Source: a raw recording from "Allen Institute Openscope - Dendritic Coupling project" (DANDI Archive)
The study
Awake, head-fixed mice, free to run on a wheel, watched Gabor-patch sequences and natural movies. After habituation, the patterns were violated in later sessions. The project asks whether coupling between apical dendrites and cell bodies of pyramidal neurons depends on how well visual input matches predictions.

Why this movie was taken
It is one of many recordings, and the excerpt was not chosen for its content. Male mouse 690226 (Cux2-CreERT2;Camk2a-tTA;Ai93, 162 days), lateromedial visual area. Layer 2/3 pyramidal neurons express GCaMP6f (brighter when calcium rises with activity). Two-photon planes recorded together: left, nominal depth 28 µm, aimed at apical dendrites (may include upper somata); right, 161 µm, aimed at cell bodies. Bright cells may ghost at the same spot in the other panel. Gabor sequences ('fixed' block: four 0.3 s images, then 0.3 s blank, every 1.5 s) run throughout; pattern-violating ones at 7.9-13.6 and 31.9-37.6 s. Mean running speed is 0 throughout. The clip lasts 50.11 s: 160 frames, about 0.31 s each, each averaging three raw frames (9.5 Hz), so faster changes are blurred. Motion-corrected and denoised by the authors; fixed contrast set separately per panel, gamma 0.7. Scale not recorded.

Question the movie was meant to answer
How, if at all, does activity in each plane relate to regular and pattern-violating sequences, and how do the two planes compare?

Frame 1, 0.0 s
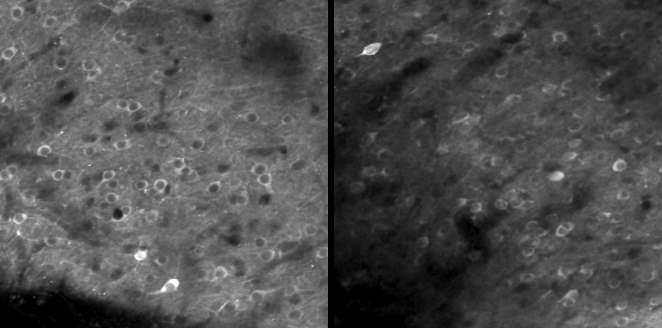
Layer 2/3 pyramidal neurons in the lateromedial area, a higher visual area, take feedforward visual drive mainly on basal and proximal dendrites, while their apical tufts in layer 1 receive much of the feedback thought to carry context or prediction. The experiment asks whether tuft and soma stay coupled when a learned Gabor sequence is violated. GCaMP6f reports calcium: somatic signals mostly follow spiking, whereas dendritic signals can reflect back-propagating spikes, local dendritic spikes or synaptic input.

The nominally superficial plane is not purely dendritic here. Many cell bodies appear as rings, because the indicator fills cytoplasm and is largely excluded from the nucleus, and they sit in a fine felt of neuropil with thin processes and bright puncta. Signals from this plane therefore mix somata, dendrites and possibly axons. The deeper plane holds somata in dimmer neuropil; dark, unlabelled bands and patches in both are probably blood vessels and their shadows.

Most neurons sit at a low, ring-like signal, while a few are bright, including a nearly filled soma in the deeper close-up. These could be active, but high indicator expression or poor health would look the same in one frame. The mouse is stationary, and this frame is the baseline during regular sequences.

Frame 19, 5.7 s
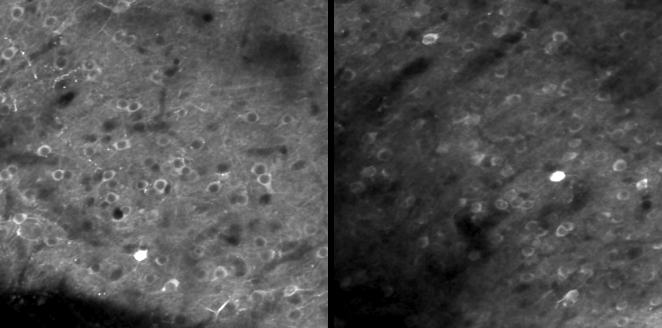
Individual layer 2/3 neurons are firing in brief, scattered bursts while the regular sequences run, so this is sparse activity rather than a population response. In the deeper plane, the spindle-shaped soma that started bright falls back to a dim ring by about 2.8 s. That fade shows its brightness was activity, not high expression or poor health. Two neighbouring somata then peak near 1.9 s, one with a lit proximal process. Both fade, but one jumps again at 4.1 s, so it probably fired a second burst. Another builds from about 2.5 s and is at the display limit from 3.5 to 5.7 s, which suggests repeated spiking.

In the superficial plane most ring-like somata barely change. The brightest, filled-looking soma is an exception: it brightens further with its radiating dendrites at about 0.3, 2.2–2.5 and 3.5 s, so it is firing, and back-propagating spikes probably reach those branches. Thick forked dendrites near the tissue edge flare at 5.0–5.4 s, and beaded processes elsewhere are lit by 5.7 s. No parent soma can be traced for either, so coupling cannot be judged. Different cells peak at different times, with no evident common locking to the 1.5 s cycle.

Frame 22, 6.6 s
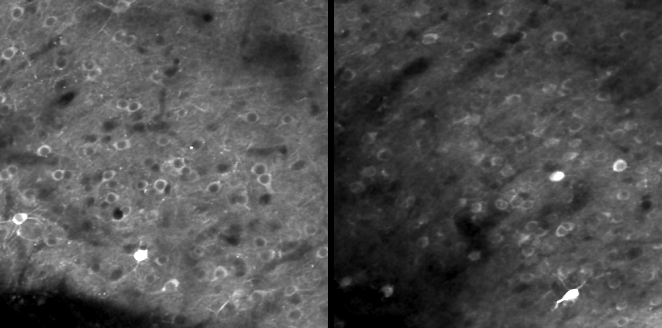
A few neurons in both planes fire nearly together while the regular sequences still run. Between 6.0 and 6.3 s, a superficial neuron at the tissue edge brightens together with the dendrites radiating from it. In the deeper plane, a spindle-shaped soma and a ring-like one rise in the same step, as do two dimmer somata. By 6.6 s the spindle cell also shows fine lit branches. Most neighbours stay flat. These fast rises probably reflect short spike bursts, with back-propagating spikes carrying calcium into proximal dendrites. That links soma and dendrite within single cells, but not to the apical tuft.

The beaded superficial processes fade over the same interval, mostly by 6.3 s, so they had a brief shared event separate from these somata. The persistently bright deep soma stays lit, consistent with continued spiking. The near-synchrony could reflect a shared visual drive, but one coincidence cannot show stimulus locking; no violation has occurred yet.

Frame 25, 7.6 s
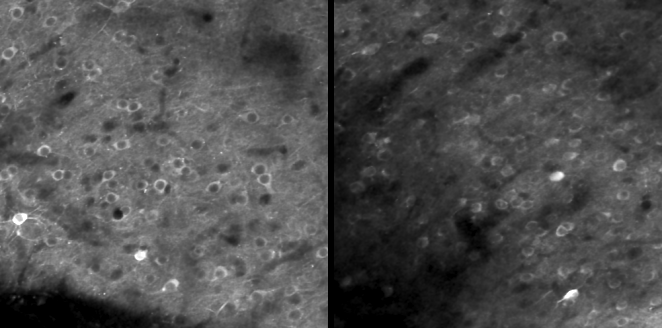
The neurons from the last burst are now mostly clearing calcium, while a few others take over, so activity stays sparse just before the first violation at 7.9 s. In the deeper plane, the spindle cell's fine branches fade by 7.2 s while its soma stays bright and dims more slowly. Thin dendrites have more membrane per volume, so they probably pump calcium out faster, though a somatic signal at the display limit can also look prolonged. The ring-like soma falls most within one step, fitting a brief spike burst.

Another deep soma brightens at 6.9 s and is nearly back to baseline by 7.6 s; a small cluster of patchy somata or processes elsewhere brightens by 7.2 s. In the superficial plane, the brightest soma loses its dendritic signal and dims, so its bursting is probably easing. The tissue-edge neuron falls by 6.9 s and then rises again with its dendrites to 7.6 s, as expected for a second burst about 1.3 s after the first. A faint superficial streak over the spindle cell's position fades too, but it may be a ghost and cannot show dendritic coupling.

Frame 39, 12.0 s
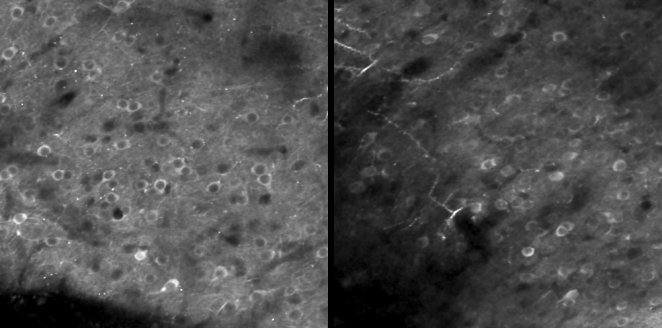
In its first seconds, the pattern-violating sequence brings only a weak, brief rise shared by both planes, while strong firing stays limited to single cells. At 8.5 s, about 0.6 s after the violation begins, neuropil across both fields brightens by roughly 2–4% and several deep somata rise slightly; this is over by 9.1 s. It could be a surprise response, but a single small rise could equally be a spontaneous fluctuation.

The long-lit deep soma fades gradually to baseline by about 11 s, too slowly for one GCaMP6f transient, so its firing probably tapered off. The spindle cell, still dimming, rises again at 8.8–9.1 s, and the superficial edge neuron relights with its dendrites at 10.7 s, so both probably fire further bursts. Superficial puncta flash at 9.8 s; one deep soma lights with a short process at 10.4 s and is nearly dim by 11.3 s, when another peaks.

Branched, beaded dendrites beside a deep vessel light by 11.3 s and are still lit at 12.0 s, joined by a second set. No lit parent soma is visible, so back-propagating spikes from out-of-plane neurons or dendritic spikes could explain them. They lack matching superficial branches, arguing against ghosts. These onsets are spread over four seconds and show no clear locking to the violation.

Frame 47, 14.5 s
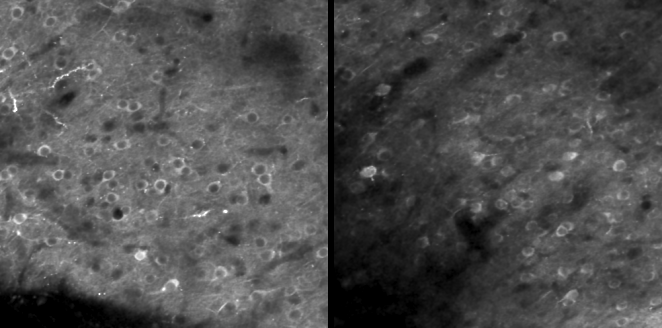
Activity stays sparse as the violation ends at 13.6 s, with a new mixed group of cells and processes active just after regular sequences resume. The deep beaded dendrites clear first: their thin branches are mostly gone by 12.9 s, while thicker segments stay faintly lit to 13.6 s, again fitting faster calcium clearance in finer processes. Within the violation, one deep soma rises at 12.3 s, dips, then climbs higher to a peak with a lit process at 13.2 s and is still fading at 14.5 s, probably two bursts; another neuron flares more weakly from 12.9 s.

At 14.5 s, a short superficial dendritic segment and a forked deep branch light in the same frame. They lie well apart laterally and neither has a ghost at its own position in the other plane, so one neuron with dendrites in both planes could have been active, or two cells could share a drive. Two deep somata light then too. A beaded superficial cluster appears at 14.2 s and intensifies, together with the main rise of a deep soma lying among its projected positions. The cluster could be its tuft, but no trunk connects them. One coincidence of each kind cannot establish coupling or a response to the resumed pattern.

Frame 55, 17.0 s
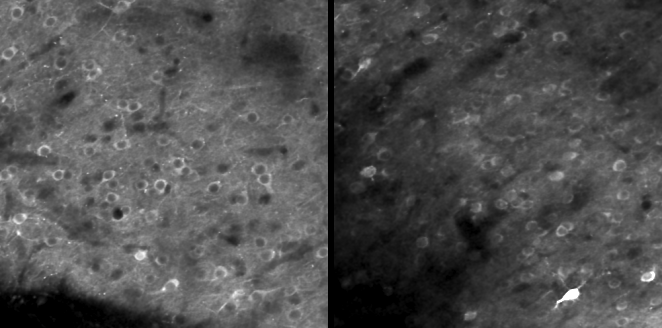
Activity stays sparse after the regular sequences resume, but the balance shifts: superficial processes fall quiet while a few deep somata fire in turn. The superficial segment and the forked deep branch that lit together at 14.5 s also fade together, mostly by 15.1 s, which keeps open that they belong to one neuron. The beaded superficial branches are still bright at 14.8 s and nearly dark by 15.4 s. A deep soma lying among their projected positions has already dimmed at 14.8 s, so soma and processes do not track each other closely, which weakens the case that they are its tuft.

In the deeper plane, a soma with a lit process peaks at 14.8 s. Another jumps at 15.1 s and decays by 16.7 s, as expected after a short burst. The spindle cell brightens by 15.4–15.8 s, dips, then rises far higher by 16.7 s; by 17.0 s fine branches are lit too. Calcium probably summed over two bursts, with back-propagating spikes reaching the dendrites. The faint superficial streak above it may be a ghost. Its two rises could fit the 1.5 s cycle, but two are too few to show locking.

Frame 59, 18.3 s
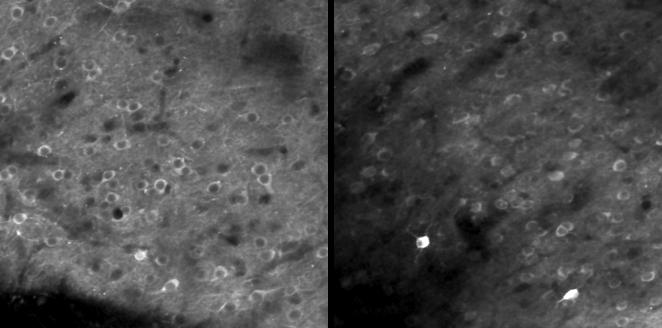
One deep soma beside the dark vessel switches from quiet to strongly active, while most of the previous group clears its calcium. This soma is a dim ring through 17.6 s, jumps by 18.0 s and fills further by 18.3 s, with thin dendrites lit around it. That probably reflects a spike burst continuing across both frames, with back-propagating spikes carrying calcium into nearby branches. No matching branches light in the superficial plane, but its tuft may lie outside that plane, so this does not show uncoupling.

The spindle cell loses its fine branch signal by about 17.6 s, while its soma dims slowly, repeating the earlier sequence. The superficial streak over it fades too, so a ghost remains possible. Several other deep somata fall back towards baseline, mostly by 17.6 s. Most superficial somata barely change. Regular sequences continue, so one neuron's abrupt onset amid others' decay again looks like sparse, staggered firing rather than a shared response.

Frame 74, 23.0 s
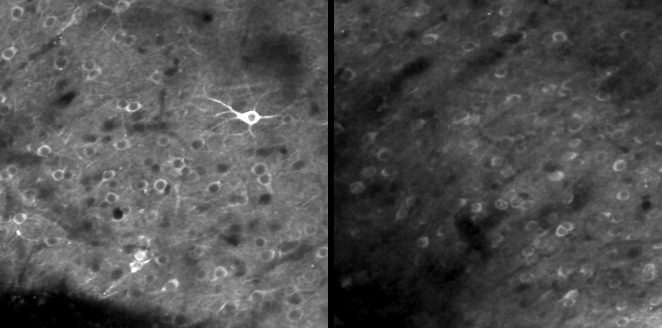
Activity moves from the deeper plane to the superficial one while regular sequences continue, still through a few cells at a time. The deep soma beside the vessel and the spindle cell stay bright to 18.9 s and then fade, the former with a small second rise at 20.2 s, so their spiking probably tapers off. Meanwhile one superficial neuron lights with its dendrites at 18.9–19.2 s and a ring-like one at 19.2–19.5 s, both probably brief bursts. Another deep soma flares at 20.5–20.8 s and is nearly dim by 21.4 s, and the plane is then quiet.

In the superficial plane, irregular patches flare at different sites at 21.4, 22.1 and 23.0 s, the first two mostly fading within about a second. The last has processes radiating from it. They are probably the edges of neurons lying just outside the plane with their dendrites, though axons remain possible. The last sits against the brightest soma, which rises only slightly, so it probably belongs to another cell.

By 23.0 s, a previously dim superficial neuron lights throughout its soma and radiating dendrites, probably a strong spike burst with back-propagation. It has no comparable deep counterpart, so it is not a ghost. With no violation occurring, such strong events evidently do not require one.

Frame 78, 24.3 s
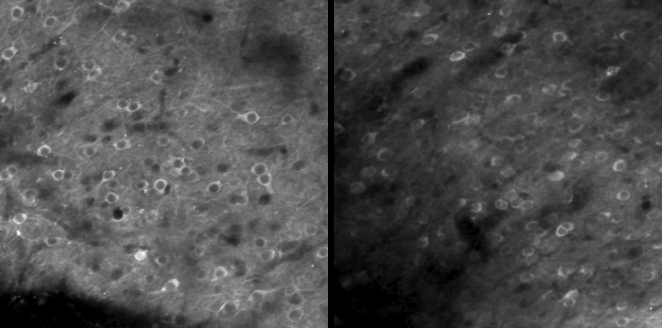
The superficial neuron that lit at 23.0 s is clearing calcium after what was probably one brief spike burst. Its finer dendrites dim first, by 23.3 s. The soma and thickest dendrite are still bright at 23.6 s, but the cell is nearly back to a dim ring by 24.3 s. This whole-cell decay within about a second fits GCaMP6f after spiking stops, and the order again suggests faster clearance in thin branches.

The patch beside the brightest soma fades over the same period and is almost gone by 24.0 s, while that soma hardly changes. This strengthens the case that the patch belongs to another cell. The bright soma is not inert, since it burst with lit dendrites in the first seven seconds; its steady level now probably reflects high resting fluorescence between bursts.

New activity stays sparse: a deep soma between vessels rises from 23.6 s, peaks at 24.0 s and starts to dim, a superficial neuron with short dendrites lights at the same time, and another deep soma brightens by 24.3 s. These staggered events during regular sequences show no shared response or coupling between planes.

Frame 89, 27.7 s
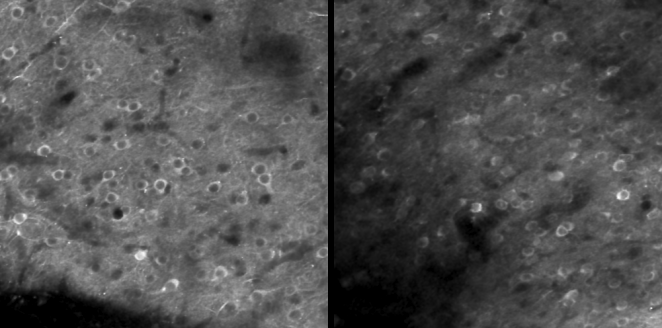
Activity falls to a near lull and then restarts with loosely shared rises, all during regular sequences. The deep soma that brightened at 24.3 s is dim again by 24.9 s, and a superficial neuron with lit dendrites clears over the same step, as expected after brief bursts. Both planes then stay mostly quiet until 25.8 s, although the Gabor cycle continues, so the images alone do not reliably drive these cells.

At 26.2–26.5 s about half a dozen scattered deep somata brighten modestly together. Another, beside a vessel, fills by 27.1 s and clears by 27.7 s. One rises at 26.5 s, dips, and rises higher by 27.7 s, probably two bursts, as a soma beside the large vessel also lights.

At 27.7 s more deep cells step up at once than in any earlier frame, and neuropil brightens weakly across both planes. A common input or a change in brain state could do this; no violation is under way. Long superficial processes light along much of their visible length in the same frame, probably dendrites carrying back-propagating or dendritic spikes, though axons are possible. They have no deep ghost. So many cells change together that this coincidence does not show coupling.

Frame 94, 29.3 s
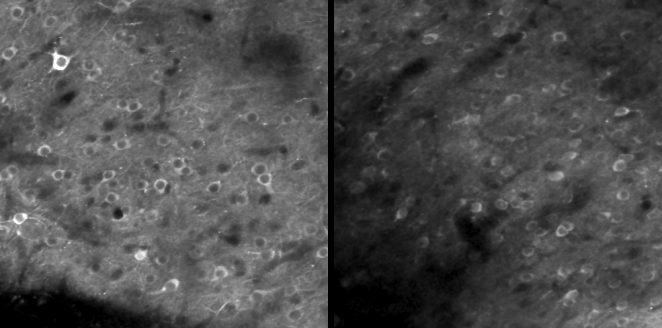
A weak rise shared by both planes peaks and then gives way to sparse firing that passes quickly between cells, still during regular sequences. At 28.0 s the neuropil is about 4–6% brighter across both fields, with many cells slightly raised, and most of this is gone by 29 s. Such a broad rise evidently needs no violation, and a common input or a brain-state change could explain it.

In the superficial plane, the long processes fade by 28.4 s. A quiet ring-like neuron starts to brighten at 28.7 s and is intense at 29.0–29.3 s, with short proximal dendrites lit. This probably reflects a spike burst that built over several hundred milliseconds and back-propagated. Its nucleus stays dark, as expected for a healthy cell. A neuron near the tissue edge joins at 29.0 s with its radiating dendrites. Neither has a comparable deep counterpart, so ghosts are unlikely.

In the deeper plane, one soma flares at 28.0 s and is nearly dim by 28.7 s. A spindle-shaped soma lights with fine branches at 28.4 s; the branches go first and the soma dims by 29.3 s, the familiar clearance order. Another soma peaks at 28.7 s, and a further one with a process lights at 29.3 s. These later, staggered onsets show no coupling between planes.

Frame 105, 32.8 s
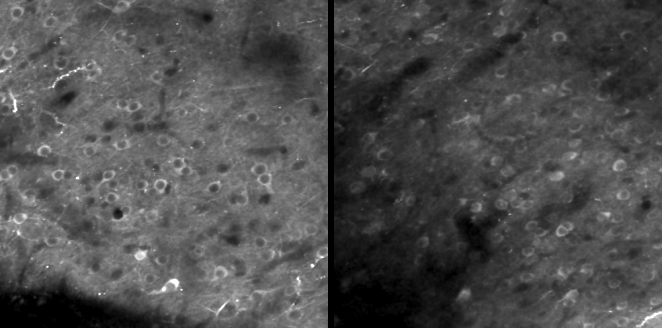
Activity stays sparse as the second violation begins at 31.9 s, but by 32.8 s several superficial processes are lit together. The intensely active superficial neuron is nearly back to a dim ring by 29.9 s, so its burst had probably ended soon after 29.3 s. At 29.9 s, the thick forked superficial dendrites that flared at 5.0 s flare again, along with two deep somata bearing lit processes; most of this signal has faded by 31 s. Superficial processes near the far edge dim and then relight at 30.9 s, suggesting two separate events. A deep soma peaks at 31.5 s. A superficial soma near the tissue edge peaks at 31.2 s, dips, and rises higher at 32.5 s, probably two bursts.

At 32.1 s, just after violation onset, both planes are fairly quiet, and no broad rise follows. The beaded segments lit at 32.5–32.8 s are the same branches as at 14.5 s. Their recurrence suggests one tuft crossing the plane, carrying back-propagating or dendritic spikes. The deep soma among their projected positions stays dark this time, which argues against it being their parent. A deep soma and a separate deep process are also lit, with no visible connection. The same branches lit under regular sequences, so this timing does not show a violation response.

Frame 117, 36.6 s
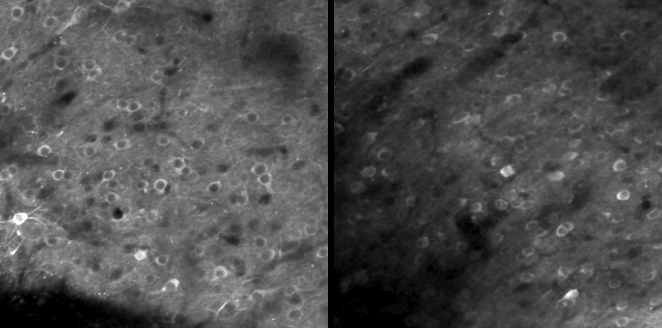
The second violation evokes no population response: single neurons fire one after another for its whole course so far. The superficial beaded processes and the deep process have mostly cleared by 33.4 s, leaving both planes quiet about 1.5 s into the violation. A deep soma with short processes then lights at 33.7–34.0 s and has largely faded by 34.7 s. The spindle-shaped deep soma fires at 34.4 s with its fine branches, which are dark by 35.3 s while the soma dims through 36.6 s. A ring-like deep neuron rises by 35.3 s and peaks at 35.6 s, and another soma follows at 36.2–36.6 s.

The superficial forked dendrites near the tissue edge brighten again at 35.3 s, after the spindle cell's onset, so they are unlikely to be simply its ghost. A long, thin superficial process lights at 35.6–35.9 s, without a visible soma. By 36.6 s, the edge neuron lights throughout its soma and radiating dendrites, probably a back-propagating spike burst, without a comparable deep counterpart. The edge neuron, the spindle cell and the forked dendrites all fired during regular sequences too, so these events show neither a violation signal nor coupling between planes.

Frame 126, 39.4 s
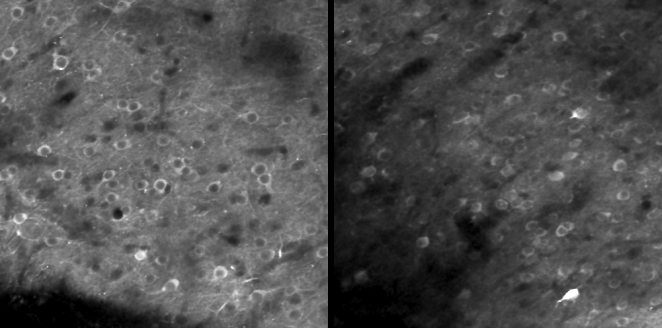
The second violation ends at 37.6 s in a near lull, and two deep neurons fire strongly only about 1.2–1.5 s later, once regular sequences are back. The superficial edge neuron and its dendrites have mostly cleared by 37.2 s, as has the brightest deep soma. Thin deep processes light at 37.5–37.8 s; they are the same branches as at 12.0 s. Far from them, a deep soma near the large vessel peaks at 37.8 s and is fading by 38.4 s.

The short superficial segment and the forked deep branch that lit together at 14.5 s do so again: both rise at 38.1 s, peak at 38.4 s and are mostly gone by 39.1 s. A second match of this kind suggests one neuron with dendrites in both planes, though two cells sharing input is possible. Which soma fires is not visible, so back-propagating and dendritic spikes cannot be told apart.

The spindle cell flares at 38.8 s and another deep soma, close to the forked branch, at 39.1 s; it did not fire at 14.5 s, so the branch is unlikely to be its own. Superficial streaks near the spindle's position may include a ghost. A distant superficial soma brightens too. The spindle cell also fired before any violation, so this timing cannot establish a response to the resumed pattern.

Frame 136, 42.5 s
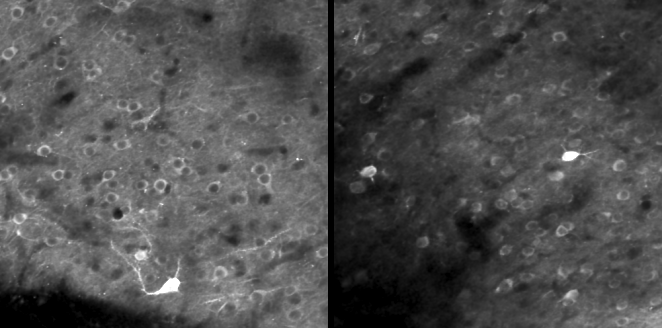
Activity stays sparse under regular sequences until 42.2–42.5 s, when strong events nearly coincide in both planes. The spindle cell stays bright through 40.3 s and then clears slowly. One deep soma flashes only at 41.0 s, as expected for a short burst, while a deep branch lit at 40.0–40.3 s fades.

At 42.2 s, a modestly lit superficial neuron near the tissue edge becomes intense, its calcium signal running along a bent, beaded dendrite, probably through back-propagation. A deep ring that brightens directly beneath it may be its ghost.

One frame later, at 42.5 s, another deep soma fills with fine branches lit, after brightening by 41.6 s and dipping to 42.2 s. It probably fired two bursts, the second stronger and back-propagating into its dendrites. A distant deep soma rises, dips and rises higher between 41.6 and 42.5 s, suggesting repeated spiking. Other superficial processes light too, but they cannot be traced to the active deep somata, and the superficial neuron starts first, so this near-synchrony does not establish coupling.

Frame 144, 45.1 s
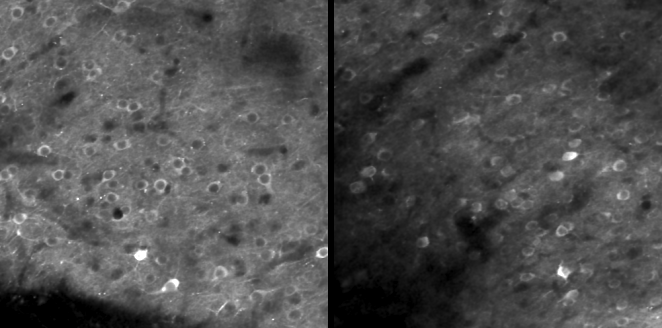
The coincident burst breaks up into sequential firing and clearance, so activity is sparse and staggered again under regular sequences. The superficial edge neuron loses most of its dendritic signal by 43.5 s, while its soma dims slowly through 45.1 s. The deep ring beneath it fades along with it, which supports the ghost reading. The neighbouring, always-bright superficial soma rises steeply at 44.8–45.1 s with faint dendrites, so it is spiking again as it did in the first seconds.

In the deeper plane, the brightest soma loses its fine branches after 42.9 s but stays intense to 44.1 s, suggesting continued or very strong spiking. The cell beside it lights at 43.8 s, peaks with a lit process at 44.1 s and is nearly dim by 44.8 s. Two other deep somata peak near 42.9 and 43.5–43.8 s, and another jumps at 45.1 s.

The short superficial segment and the forked deep branch light together a third time, rising at 43.2 s and peaking at 43.5 s; neither has lit clearly on its own. This makes one neuron spanning both planes the likeliest reading, though shared input is not excluded. The beaded superficial cluster of 14.5 and 32.8 s returns at 44.1 s, without its candidate deep soma. No parent soma is traceable for either, so tuft-to-soma coupling still cannot be shown.

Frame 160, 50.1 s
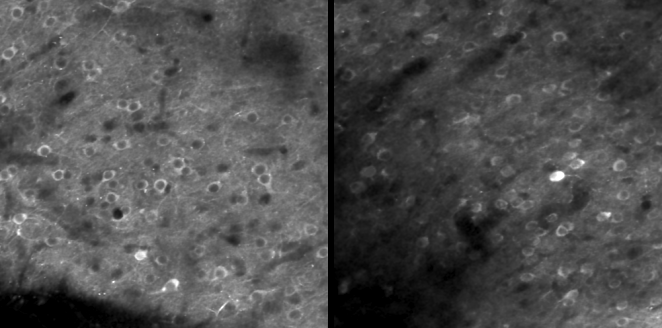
Layer 2/3 activity stays sparse to the end of the clip, with deep neurons firing in turn under regular sequences. One deep soma fires with a long lit process at 45.7–46.0 s, probably by back-propagation. The process fades by 46.6 s, while the soma stays bright to 47.6 s. Two other somata light at 46.3–46.6 s and have largely cleared by 47.6 s, when two distant cells take over. In the superficial plane, processes radiating from one point flare at 47.0 s, perhaps a neuron just outside the plane or a trunk branching into it.

A further deep soma jumps at 47.9 s, decays to 49.8 s and jumps again at 50.1 s with a thin process, probably two bursts. Their onsets are about 2.2 s apart, which does not match the 1.5 s cycle. The forked superficial dendrites near the tissue edge flare once more at 48.8 s and have mostly faded by 50.1 s, with no matching deep flare, so they are not a ghost. The two bright superficial somata clear slowly.

Across the clip, neither violation evokes a consistent population response. One superficial segment and one deep branch were active together three times, but no tuft can be traced to its soma, so tuft-to-soma coupling remains unresolved.

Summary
Layer 2/3 pyramidal neurons combine feedforward drive, thought to arrive mainly on basal and proximal dendrites, with feedback to apical tufts. Here GCaMP6f shows sparse, mostly staggered activity: single neurons brighten, probably after spike bursts, then clear calcium while others take over. Both planes contain somata and processes.

Deep somata fire in turn throughout, sometimes with lit dendrites (16.7–18.3, 42.5 and 46.0 s), probably through back-propagating spikes. Superficial whole-cell events include 2.2, 10.7, 23.0, 29.0 and 36.6 s. Processes without a visible parent soma also light, and the same sets return: a beaded superficial cluster (14.5, 32.8, 44.1 s), forked superficial dendrites (5.4, 30.3, 35.3, 48.8 s) and deep branches (12.0, 37.8 s). Fine branches usually dim before somata.

Near-lulls occur around 25 s during regular sequences and during the second violation (33.4 and 37.2 s). Weak neuropil rises shared by both planes occur at 8.5 s and, more strongly, at 27.7–28.0 s. The clip ends with one deep soma strongly active.

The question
This movie answers the question only partly. Neither plane shows a consistent population response to the violations. A 2–4% rise in both planes at 8.5 s follows the first violation's onset by 0.6 s, but the second violation (31.9 s) brings none and a larger rise comes at 28.0 s during regular sequences. Event onsets are no more frequent during violations (about 1.8 per second superficially and 1.5 deep) than during regular sequences (about 2.8 and 2.5), and they show no common locking to the 1.5 s cycle. Two violations cannot exclude small or cell-specific responses; in mouse visual cortex, studied over several days, many layer 2/3 neurons did respond differently to pattern violations [PMC10860604].

Somata and processes are active in both planes. One superficial segment and one forked deep branch lit together on all three occasions either was clearly active (14.5, 38.4, 43.5 s), within one 0.3 s frame and without ghosts. This is the clip's best sign of a dendrite–dendrite link across depth, probably within one neuron. No superficial tuft can be traced to a deep soma, so tuft-to-soma coupling is unresolved. The mouse was stationary, so running cannot explain the bursts.

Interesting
1. The segment and branch that lit together three times could be one neuron's dendrites in both planes, or two cells sharing input. The co-activity is clear; that they are one cell is moderately likely. A z-stack with single-cell labelling would settle it and reveal whether the parent soma fired each time.

2. Beaded, branched dendrites light extensively in the deeper plane with no lit parent soma (11.3–12.9 s). They could carry back-propagating spikes from out-of-plane neurons or local dendritic spikes. The event is clear, its origin uncertain. Fast volumetric imaging could trace the parent and show whether it fired.

3. One superficial soma looks filled throughout yet bursts with lit dendrites at 0.3–7 s and again at 45.1 s, so a filled appearance does not mean an inactive or dying cell. At the matching place in recordings of this mouse one and two days later, a soma with a dark nucleus also fires in bursts. I am moderately confident it is the same cell; its high resting level here may reflect the exact plane or recent firing.

4. Soma-sized dark gaps persist among labelled superficial neurons. Some may be interneurons, glia or pyramidal cells without indicator; others may be vessels. The gaps are clear, their identity a guess. Vascular dye and post-hoc staining for NeuN, GABA and glial markers would show how much of the population goes unseen.

